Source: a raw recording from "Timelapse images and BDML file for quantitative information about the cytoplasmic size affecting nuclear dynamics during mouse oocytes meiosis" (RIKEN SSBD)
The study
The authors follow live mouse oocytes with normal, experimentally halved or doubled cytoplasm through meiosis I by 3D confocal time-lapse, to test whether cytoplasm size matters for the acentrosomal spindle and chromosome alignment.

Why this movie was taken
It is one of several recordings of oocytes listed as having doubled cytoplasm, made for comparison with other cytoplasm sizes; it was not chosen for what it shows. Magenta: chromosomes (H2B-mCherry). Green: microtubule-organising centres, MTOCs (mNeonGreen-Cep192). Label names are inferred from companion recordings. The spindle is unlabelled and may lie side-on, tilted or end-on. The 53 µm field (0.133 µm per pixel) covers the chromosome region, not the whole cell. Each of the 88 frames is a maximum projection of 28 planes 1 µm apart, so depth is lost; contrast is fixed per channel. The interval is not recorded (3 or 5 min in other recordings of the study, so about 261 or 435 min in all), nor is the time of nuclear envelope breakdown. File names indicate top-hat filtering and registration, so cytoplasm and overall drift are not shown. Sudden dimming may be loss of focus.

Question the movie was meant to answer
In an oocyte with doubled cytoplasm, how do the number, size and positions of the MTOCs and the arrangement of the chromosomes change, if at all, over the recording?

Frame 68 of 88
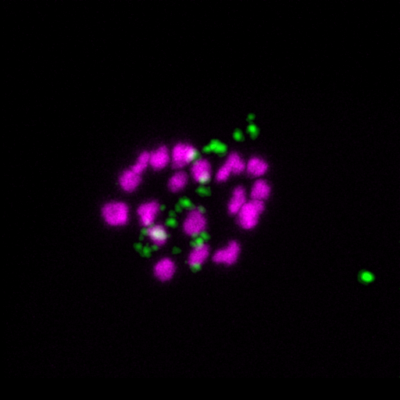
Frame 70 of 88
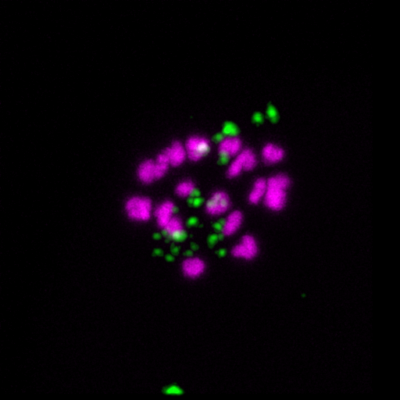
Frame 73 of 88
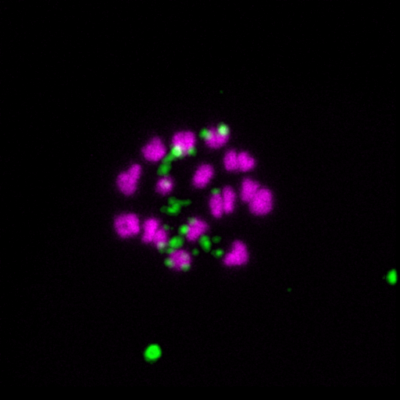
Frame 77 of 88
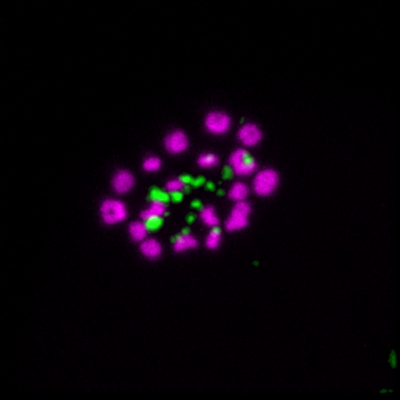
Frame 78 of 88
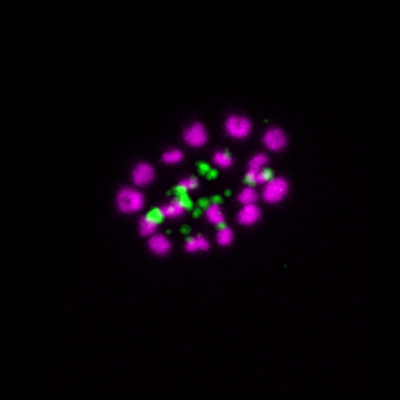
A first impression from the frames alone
A late MTOC jumps into the assembly just before the spindle seems to turn end-on. Seen: a large compact Cep192 body enters view by frame 70, lies well outside the ring at frame 73, covers about 11 µm in one frame while the ring hardly moves, and is at the chromosome margin by frames 74-75. Between frames 75 and 76-77, outer bivalents become round and the two Cep192 groups converge in projection, as if the spindle turned toward the viewing axis. Established: dynein can haul cytoplasmic MTOCs along microtubules in mouse oocytes. Inference: adding a strong nucleating centre to one flank could unbalance forces and turn the spindle. The order of events fits, but it is a single coincidence, and the assembly had already rocked at frames 60-68 without such an arrival.

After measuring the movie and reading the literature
MTOC jump is real; causing turn not shown
In one mouse egg cell with doubled cytoplasm, a bright microtubule-organising body moved about 11 µm to the chromosomes between two frames, and two frames later the chromosome group seemed to tip end-on, but only one of two such fast arrivals in this cell was followed by a tip and another cell tipped twice with no arrival seen, so a causal link is not shown.

What cannot be shown comes first: a causal claim needs the spindle axis in three dimensions, labelled microtubules and a perturbation. None is available in maximum projections.

Mouse oocytes build the first meiotic spindle from many MTOCs, drawing some in from the cytoplasm. Here a compact Cep192 body entered from the lower edge at frame 70, crept inward by 1.7-2.6 µm per frame, then moved 10.8 µm relative to the chromosomes between frames 73 and 74, ending 0.7 µm from them in projection. Its size and intensity were unchanged and the chromosomes correlated normally, so a dropped frame or different object is unlikely. The step is about four to seven times the published mean speed in mouse meiosis I, where speeds have a long tail. Projection can only shorten a lateral path, so it did not create the jump, but contact in depth is not proved.

Two frames later the arrangement changed sharply: chromosome correlation fell from 0.81 to 0.59. MTOC spread fell from 46 px at frame 73 to 29 at 77; the higher values at 74-75 include the incoming body and are discounted. Peripheral chromosome profiles became more numerous but not rounder. Chromatids later separate in an end-on-like view. Tilt is the simplest reading, but MTOC clustering seen in projection could mimic part of it.

The causal reading is not supported. Of two fast captures in this movie, one was followed by an end-on collapse. The other, docking at frame 52 on the same flank after 5.1 and 4.5 µm steps, was not: spread stayed 37-48 px through frame 60. In doubled oocyte L1, two end-on episodes occurred without a visible arrival. The electrofusion control also shows end-on views, but with one time point in six it cannot exclude arrivals. The sharpest rearrangement in the main movie after frame 20, at frame 63, had none.

Some measurements lean the other way. Low chromosome correlation lies at or within two frames after all three larger contacts (frames 49, 52, 76), and no unusual turning precedes frame 74. Against shifted times this gives p = 0.13-0.18, or 0.35-0.39 with three smaller contacts added, in one oocyte with contacts chosen by eye. A weak effect is not excluded.

Coincidence is the best explanation (about 65%), with direct cause (13%) and common cause (12%) open. Capture itself is known (PMC5051731). A review states that cytoplasmic MTOCs help coordinate spindle orientation; its cited paper could not be opened. What remains new is one long late step and an unproven succession.

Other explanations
1. Captured MTOC causes the turn: about 13%. For: contact precedes the change; all three larger contacts are near low chromosome correlation. Against: 1 of 2 fast captures lacked the end-on turn, 2 L1 episodes lacked a seen arrival, p=0.13-0.39.
2. Common cause, such as a new microtubule connection or flow pulling the body and turning the spindle: about 12%. For: close timing. Against: the ring hardly moves during the jump; no label for microtubules or flow, and registration hides bulk motion.
3. No rotation, only MTOC clustering or pole shortening: about 7%. For: MTOCs coalesce during 76-85, and roundness does not rise. Against: chromosomes rearrange sharply at 76, and chromatids separate in an end-on-like view at 87-88.
4. Artefact (dropped frame, registration, different object): about 3%. Against: normal chromosome correlation and unchanged body at 73-74.

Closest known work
Nearest opened: PMC5051731 (passages read). Same: centripetal stop-and-go MTOC motion and capture in mouse meiosis I, long-tailed speeds, mean 8.7 ± 6.0 x10^-3 µm/s at about 3.5 min sampling. Differs: this step is about 4-7 times that mean, late, in doubled cytoplasm; passages read do not address spindle turning. Left as new: one unusually long late step, and an unproven succession of capture and turn.
PMC13588283 (opened, passages read): a review saying cytoplasmic MTOCs help coordinate bipolar spindle orientation in mouse oocytes, citing Londoño-Vásquez 2022. Same: general link of cytoplasmic MTOCs to orientation. Differs: no single capture event described in the passage.
PMC8792338 (the cited paper; tried, unavailable): not tested.
PMC4501430 (opened, one passage): dynein-dependent movement of cytoplasmic MTOCs; the paper is about fragmentation.
PMC7253481 (opened, passages): spindle bipolarization in meiosis I; passages read do not address capture or turning.
PMC6063951 (abstract only): bivalent rotation and MTOC asymmetry, not whole-spindle turning after capture.

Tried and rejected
Dropped frame or identity swap at 73-74: unlikely. Roundness as evidence of end-on turning: negative. MTOC spread at frames 74-75: discounted because the incoming body was not removed. Pole clustering by k-means: the script failed and was replaced by MTOC-cloud spread. L6 MTOC spread: unreliable, because poles lie outside the analysis window, and not used. The right-hand large body at the margin at frame 49 is faint or absent at 50; capture, breakup and leaving focus cannot be told apart. Contacts at 31, 35 and 44 were assigned from tracks and by eye and not individually verified.

